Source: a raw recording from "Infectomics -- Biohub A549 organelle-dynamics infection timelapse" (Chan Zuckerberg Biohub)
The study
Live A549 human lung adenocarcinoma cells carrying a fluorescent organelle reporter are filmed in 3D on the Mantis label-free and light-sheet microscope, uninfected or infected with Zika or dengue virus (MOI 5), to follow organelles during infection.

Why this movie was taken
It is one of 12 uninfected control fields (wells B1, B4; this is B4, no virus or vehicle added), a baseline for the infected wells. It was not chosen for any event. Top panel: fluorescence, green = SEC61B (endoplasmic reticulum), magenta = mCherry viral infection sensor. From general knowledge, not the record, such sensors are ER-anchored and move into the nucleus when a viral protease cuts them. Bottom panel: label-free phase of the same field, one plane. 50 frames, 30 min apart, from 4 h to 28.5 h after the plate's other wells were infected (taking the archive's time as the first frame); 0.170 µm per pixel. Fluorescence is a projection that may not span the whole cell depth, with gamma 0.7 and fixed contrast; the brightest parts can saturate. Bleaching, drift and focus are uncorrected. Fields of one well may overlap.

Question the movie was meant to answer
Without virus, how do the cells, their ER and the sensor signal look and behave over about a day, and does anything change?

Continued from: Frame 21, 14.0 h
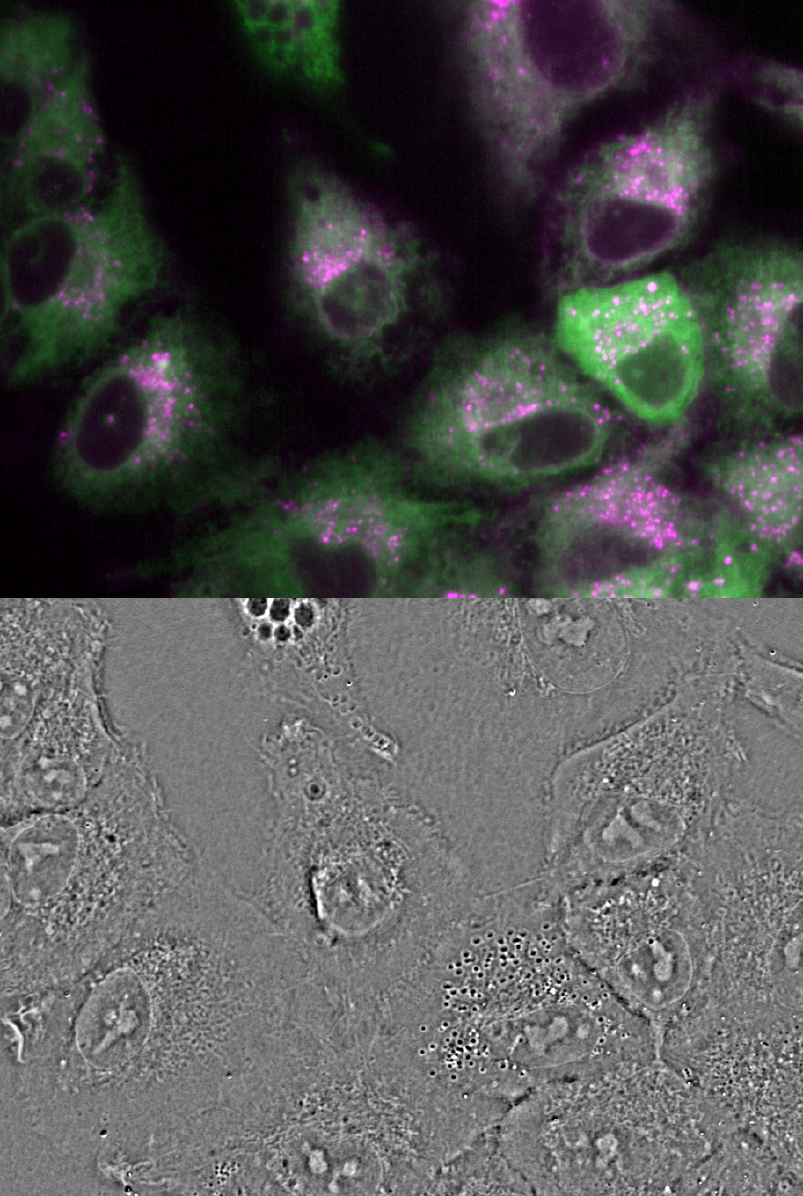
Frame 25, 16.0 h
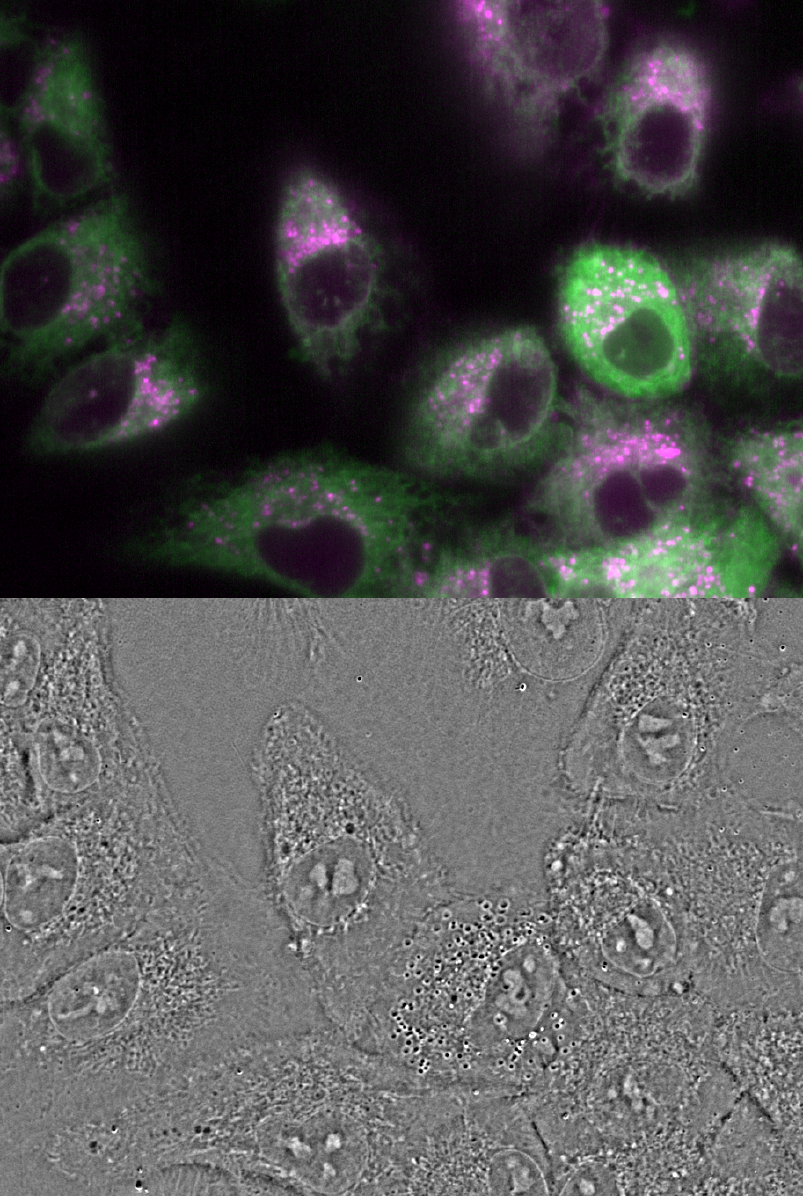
The upper compact cell breaks away from the bright former spindle cell. After allowing for a small shared field shift, its nucleus travels roughly 14 µm and turns lengthwise, and by 16.0 h thin fibres span the widening gap, probably last adhesions. This strengthens the repolarisation reading. The bright cell loses its rear stalk by 14.5 h, rounds with a beaded margin, then settles into an oval. Its nuclear rim and nucleolus persist, so this is loss of polarity, not mitosis.

The folded nucleus swings upright and its small lobe swings with it, good evidence that the inlet belongs to the envelope. The nucleus below it shows two lobes at 15.0 h, one notched body at 15.5 h and a thin SEC61B septum at 16.0 h. Without rounding, a deep fold seen at changing depth is likelier than division.

The lower compact cell masses its puncta between nucleus and leading tip; its vesicle is gone by 14.5 h, perhaps processed or out of focus. The vacuolated cell has left by 16.0 h. Nuclei remain free of sensor accumulation.

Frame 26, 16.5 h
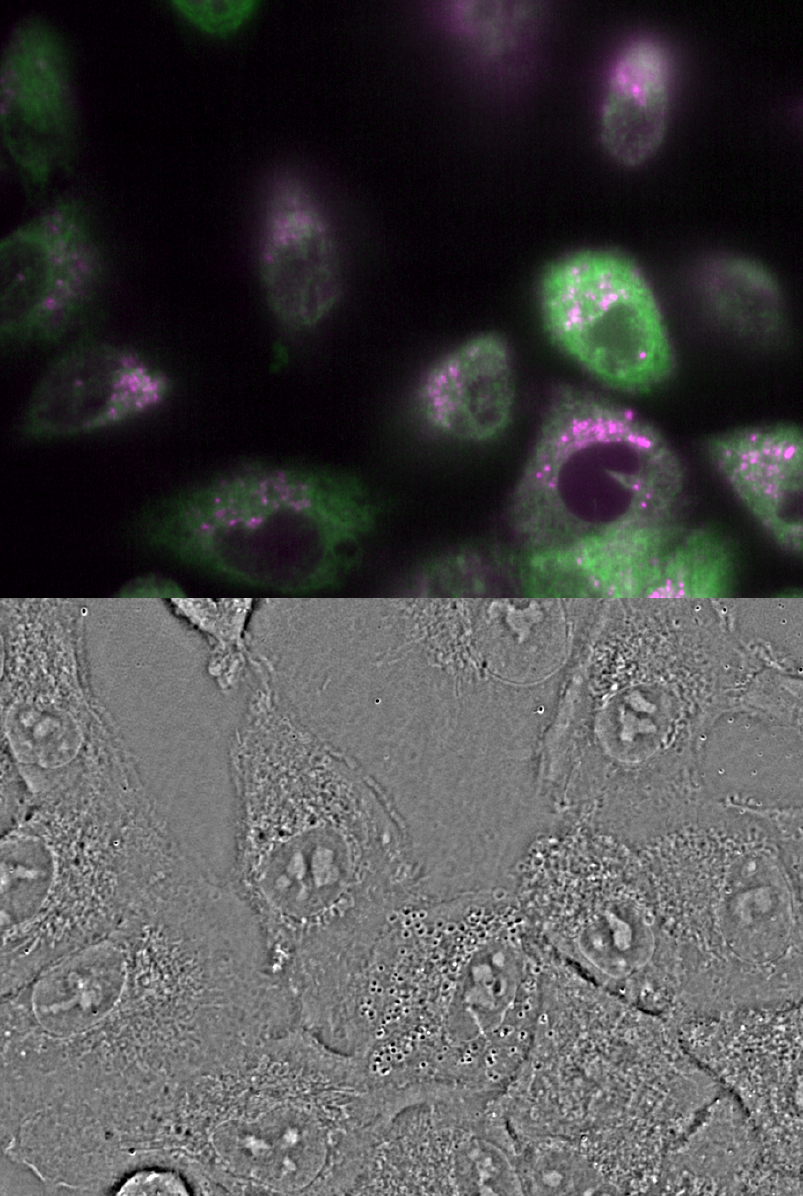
The nucleus with the thin septum now proves to be one body with a deep cleft: a SEC61B-lined wedge enters from one side and ends short of the other, so the lobes join. This supports an envelope fold over division into two nuclei. The sensor puncta form an arc along the opposite rim, and the nucleus stays free of mCherry accumulation.

This cell is probably also thickening. Fluorescence again appears to sit higher, since the flat neighbours' ER has shrunk to blurred caps while their phase outlines remain spread, yet this nucleus stays sharply rimmed. In phase its nucleus is replaced by granular cytoplasm while neighbouring nuclei remain visible, as if it had lifted off the substrate side. Crowding could push it up; early mitotic rounding is possible but unproven.

A thick, SEC61B-rich cell enters the upper gap and its narrow process meets the lower compact cell's leading tip, setting up a new contact. Another rounded cell appears at the lower-left border, either detaching or mitotic.

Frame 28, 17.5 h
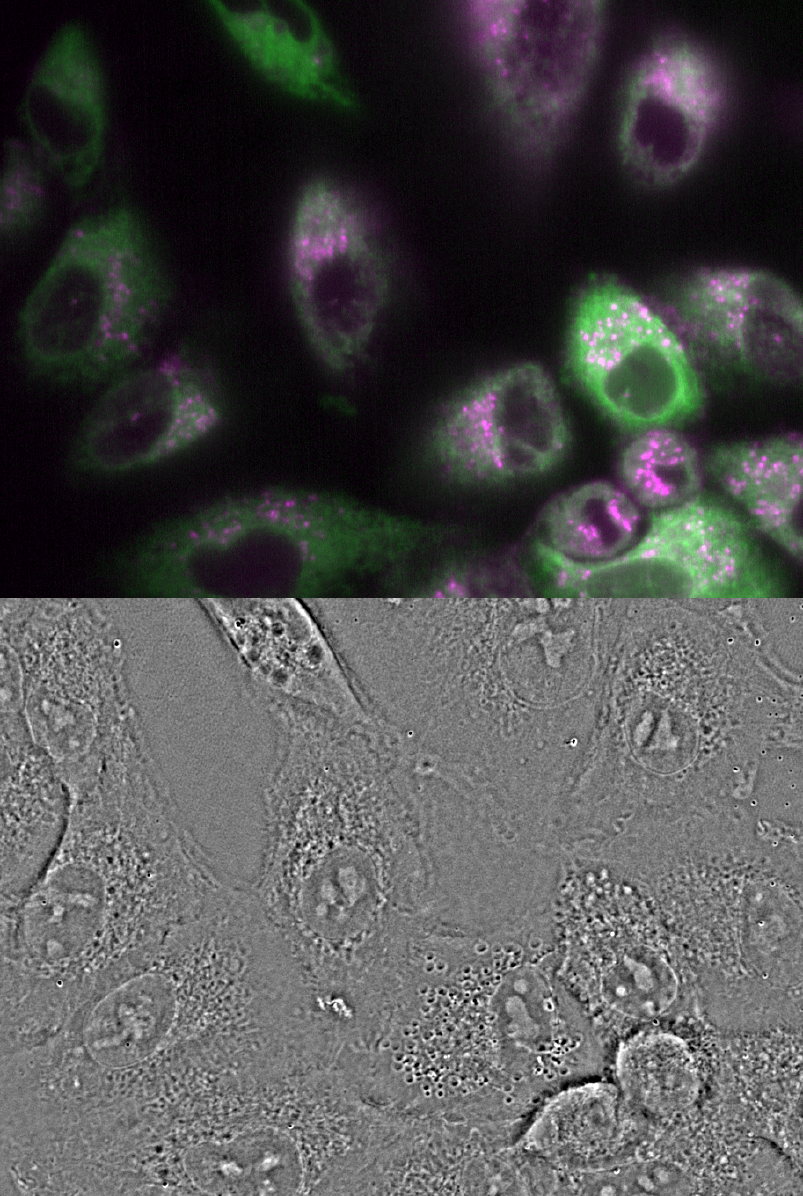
The cell with the cleft nucleus has divided, so its thickening was early mitotic rounding rather than crowding. It goes from a visible interphase-like nucleus to two cells within an hour. At 17.0 h it is a sphere about 21 µm across, where a smaller, irregular SEC61B-free zone replaces the smooth-rimmed nucleus, probably the chromosome and spindle region. Anaphase and furrowing fell between frames. By 17.5 h two daughters touch, and the lower one is already elongating, probably readhering. The earlier cleft may have been a pre-mitotic envelope invagination, though an older fold is possible.

Both daughters inherit puncta, now clustered against their central ER-free zones. This follows the puncta's position beside chromatin and does not show sensor release.

The bright neighbour rounds with a beaded margin at 17.0 h, then relaxes, keeping its nuclear rim: transient contraction, not mitosis. The SEC61B-rich cell pushes further into the upper gap; its round inclusions suggest it may be the vacuolated cell returning. The rounded border cell left view, its fate unknown.

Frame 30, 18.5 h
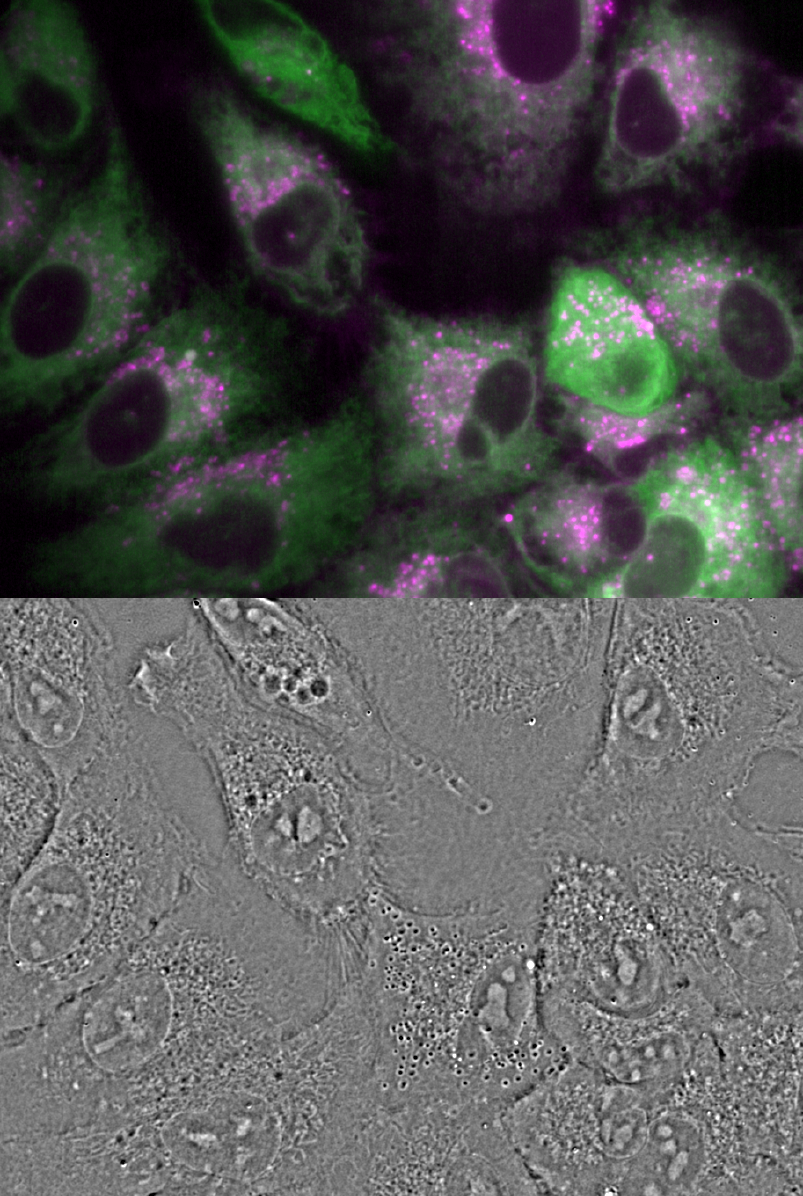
The two daughters are completing mitotic exit. By 18.0 h they have already lost the bright rounded phase edge and settled into a flat junction, showing that readhesion takes about half an hour to an hour. By 18.5 h each has a compact, ER-bordered nucleus with several small nucleoli in phase, as expected once rRNA transcription resumes. The upper daughter's nucleus lies crosswise, wedged beneath the bright cell. Puncta regroup on one side of each nucleus, probably with the centrosome, and the nuclei stay dark in mCherry.

The lower compact cell now steers into open space. Its nucleus travels about 10 µm, a ruffle forms at its tip beside the SEC61B-rich cell, and its rear pulls away from the granule-filled cell, leaving retraction fibres. The SEC61B-rich cell extends a thin, beaded process with no visible ER.

The fluorescence plane has probably dropped, restoring spread ER in flat cells. The folded nucleus now shows two ER-separated lobes, but phase still favours one folded nucleus.

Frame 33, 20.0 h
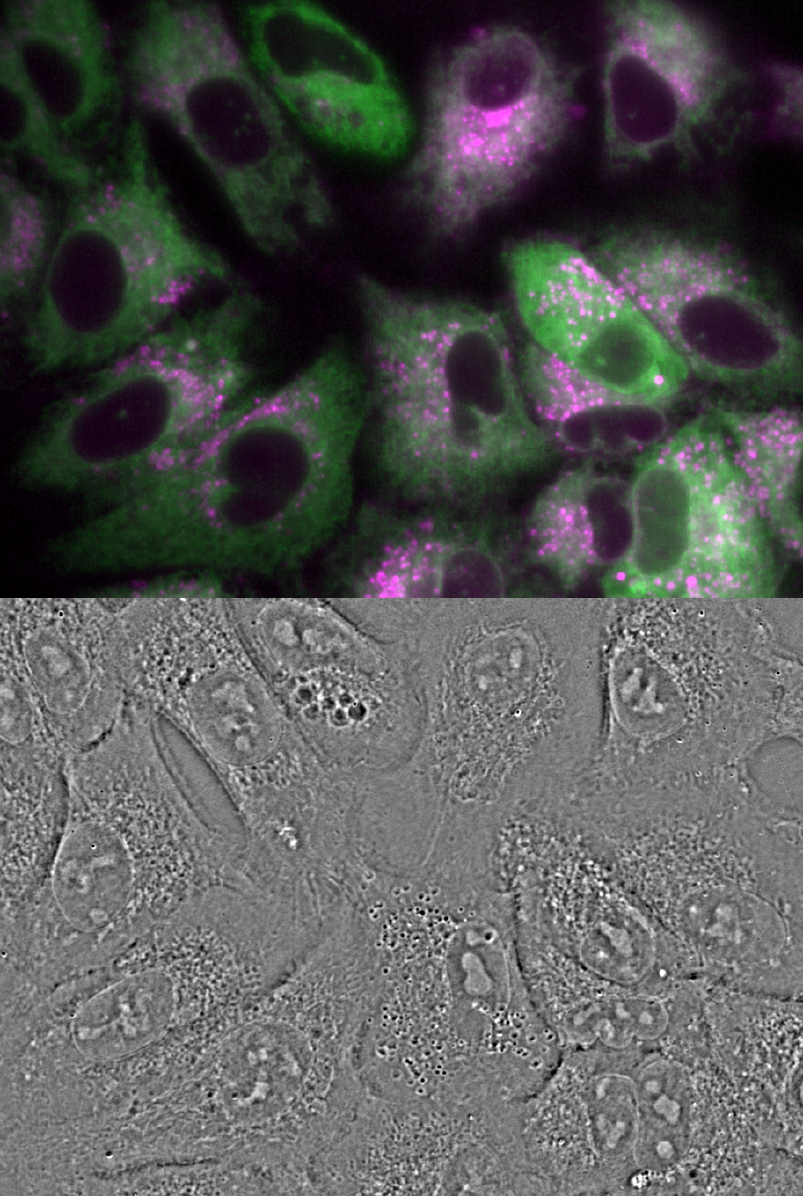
The SEC61B-rich cell gives up a long protrusion it had been feeding with ER. By 19.0 h ER fills most of the beaded process. At 19.5 h its tip lies beside the advancing front of the bright former spindle cell, and by 20.0 h the process is gone and the cell is a broad oval behind a rounded lamella. Contact-triggered retraction is plausible, but tension alone could do this. The bright cell has meanwhile repolarised from its blunt shape into a taper toward the gap.

The lower compact cell migrates away from that gap, its nucleus travelling nearly 20 µm as its rear narrows. The giant cell draws in by 19.0 h, leaving retraction fibres; a smaller cell with clustered puncta occupies its place by 20.0 h, its identity uncertain.

The granule-filled cell's two nuclear lobes now visibly join, confirming one folded nucleus. The upper daughter's elongated nucleus shows small indentations, perhaps from crowding against the bright cell. Nuclei still show no sensor accumulation.

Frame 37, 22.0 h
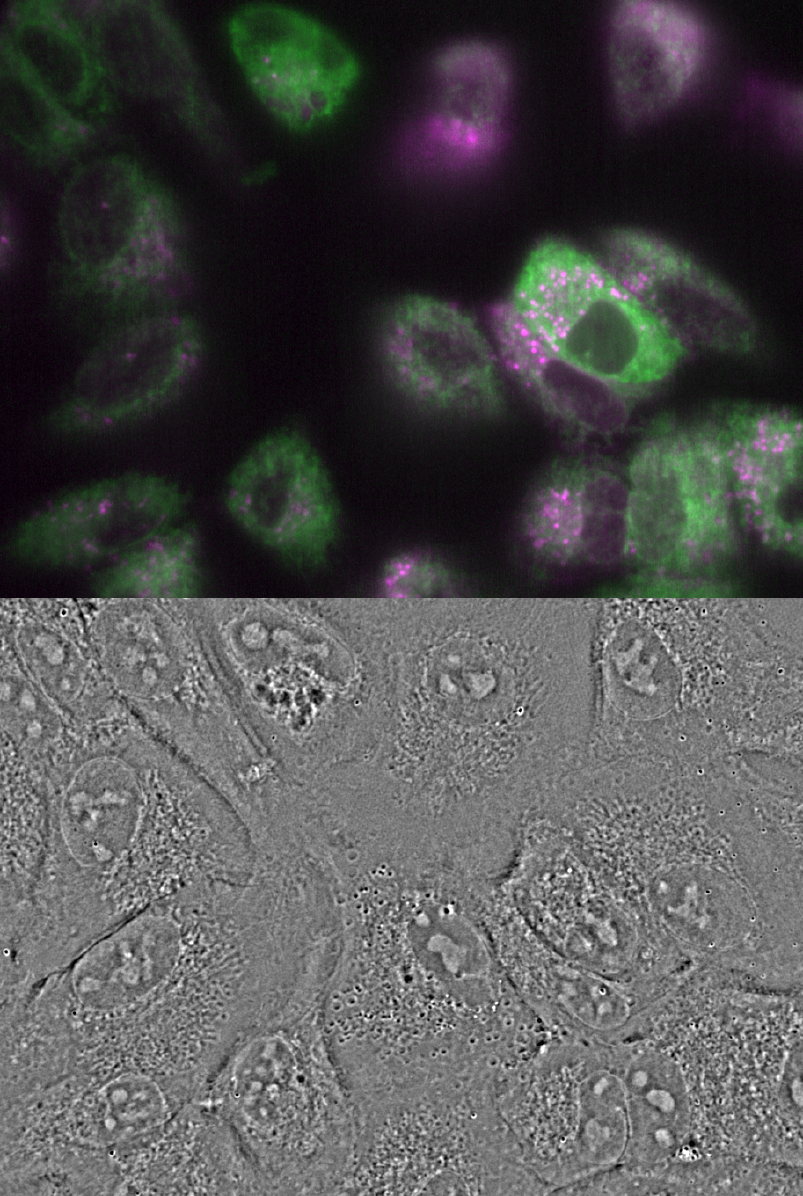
The spread cell beside the granule-filled cell divides, the third clear division in this uninfected field. At 20.0 h its nucleus is still sharply ER-rimmed but deeply notched on the side facing its puncta. By 20.5 h SEC61B strands cross that region, the nucleus is gone in phase and the cell draws in while keeping long processes. Its neighbours' nuclei stay clean, so envelope breakdown is likelier than a focus effect. Two rounded daughters stand side by side by 21.0 h, with blebs near their junction as cortical contraction could produce; the spindle stages fell between frames.

A thin link with a bright centre joins the daughters at 21.5 h, probably a midbody-bearing bridge, and a remnant persists at 22.0 h. By then they have flattened and show several nucleoli. Both had lobed ER-free areas at 21.5 h, fitting re-forming nuclei.

Fluorescence has shifted upward again: flat cells show only ER caps while phase shows them spread. mCherry over some nuclei is therefore probably overlying cytoplasm, not cleaved sensor.

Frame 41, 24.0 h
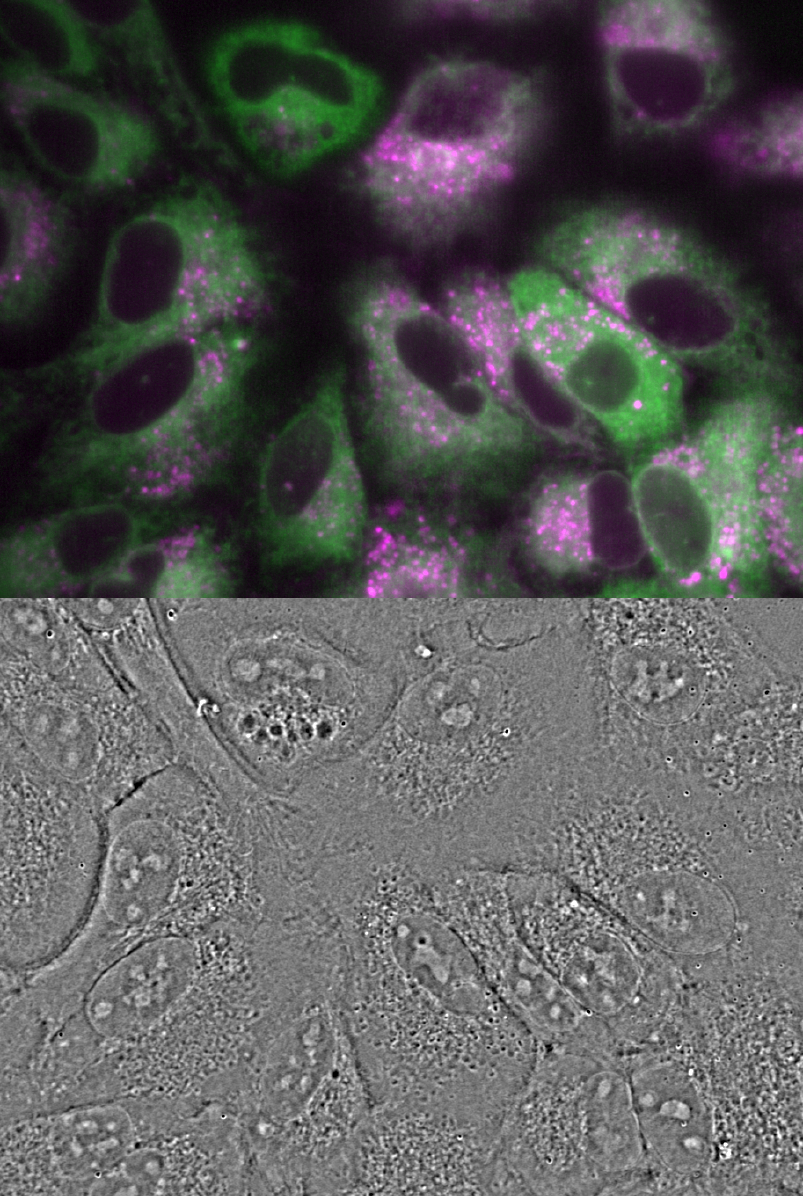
The cells settle into a closer-packed layer while keeping interphase organisation; no new division is visible. The youngest daughter nearer the field centre polarises: it is compact at 22.0 h, narrows from 23.0 h, and by 24.0 h has a pointed ER-filled tip and an elongated nucleus. This is probably cytoskeletal polarisation as it resumes migration after cytokinesis.

The SEC61B-rich cell's nucleus curves around its cluster of round inclusions, which sit in the hollow with some puncta. The inclusions could be indenting it, or a centrosome-Golgi region could shape it. The older daughter wedged beside the bright cell now has a narrow, tapered nucleus, as lateral crowding could produce. At the left, a cell develops a smooth, convex margin against its neighbour from 23.0 h.

The fluorescence plane has probably dropped: flat cells regain spread ER and cleanly dark nuclei by 24.0 h. This supports the earlier reading that nuclear mCherry was overlying cytoplasm. The granule-filled cell's nucleus keeps its small attached lobe, a persistent fold.

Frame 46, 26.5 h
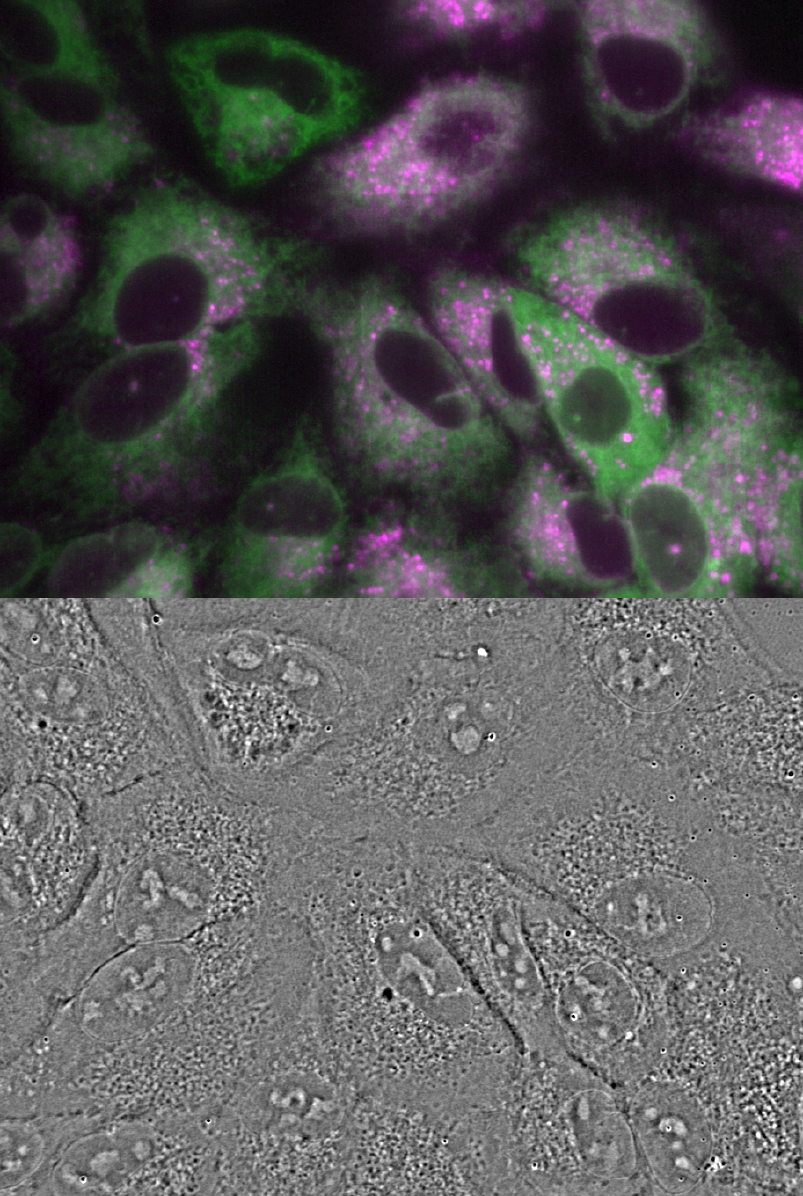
The packed cells keep rearranging by sliding along their contacts. The older daughter's nucleus, now narrower and more upright, shifts by about 11 µm relative to the bright cell's nucleus beside it. Active crawling and lateral squeezing would explain both.

The youngest daughter loses its pointed tip, and by 26.0 h its nucleus lies crosswise, so its polarity was short-lived. The sensor-rich cell at the top instead elongates, with puncta extending along its axis from the nucleus.

At the left border, the convex-edged cell withdraws and has a rounded edge by 25.0 h. At 25.5 h it is compact and round, with an irregular, bar-like ER-free zone beside its puncta. By 26.0 h two small ER-rimmed nuclei lie there as the cytoplasm flattens, so it has probably divided, although no furrow is seen and part of the cell is out of view.

The SEC61B-rich cell's nucleus stays curved while its inclusions look more finely granular, through dispersal or focus. A SEC61B strand still marks the folded nucleus's cleft. ER blurs at 25.5 h and recovers, probably with focus; nuclei show no sensor accumulation.

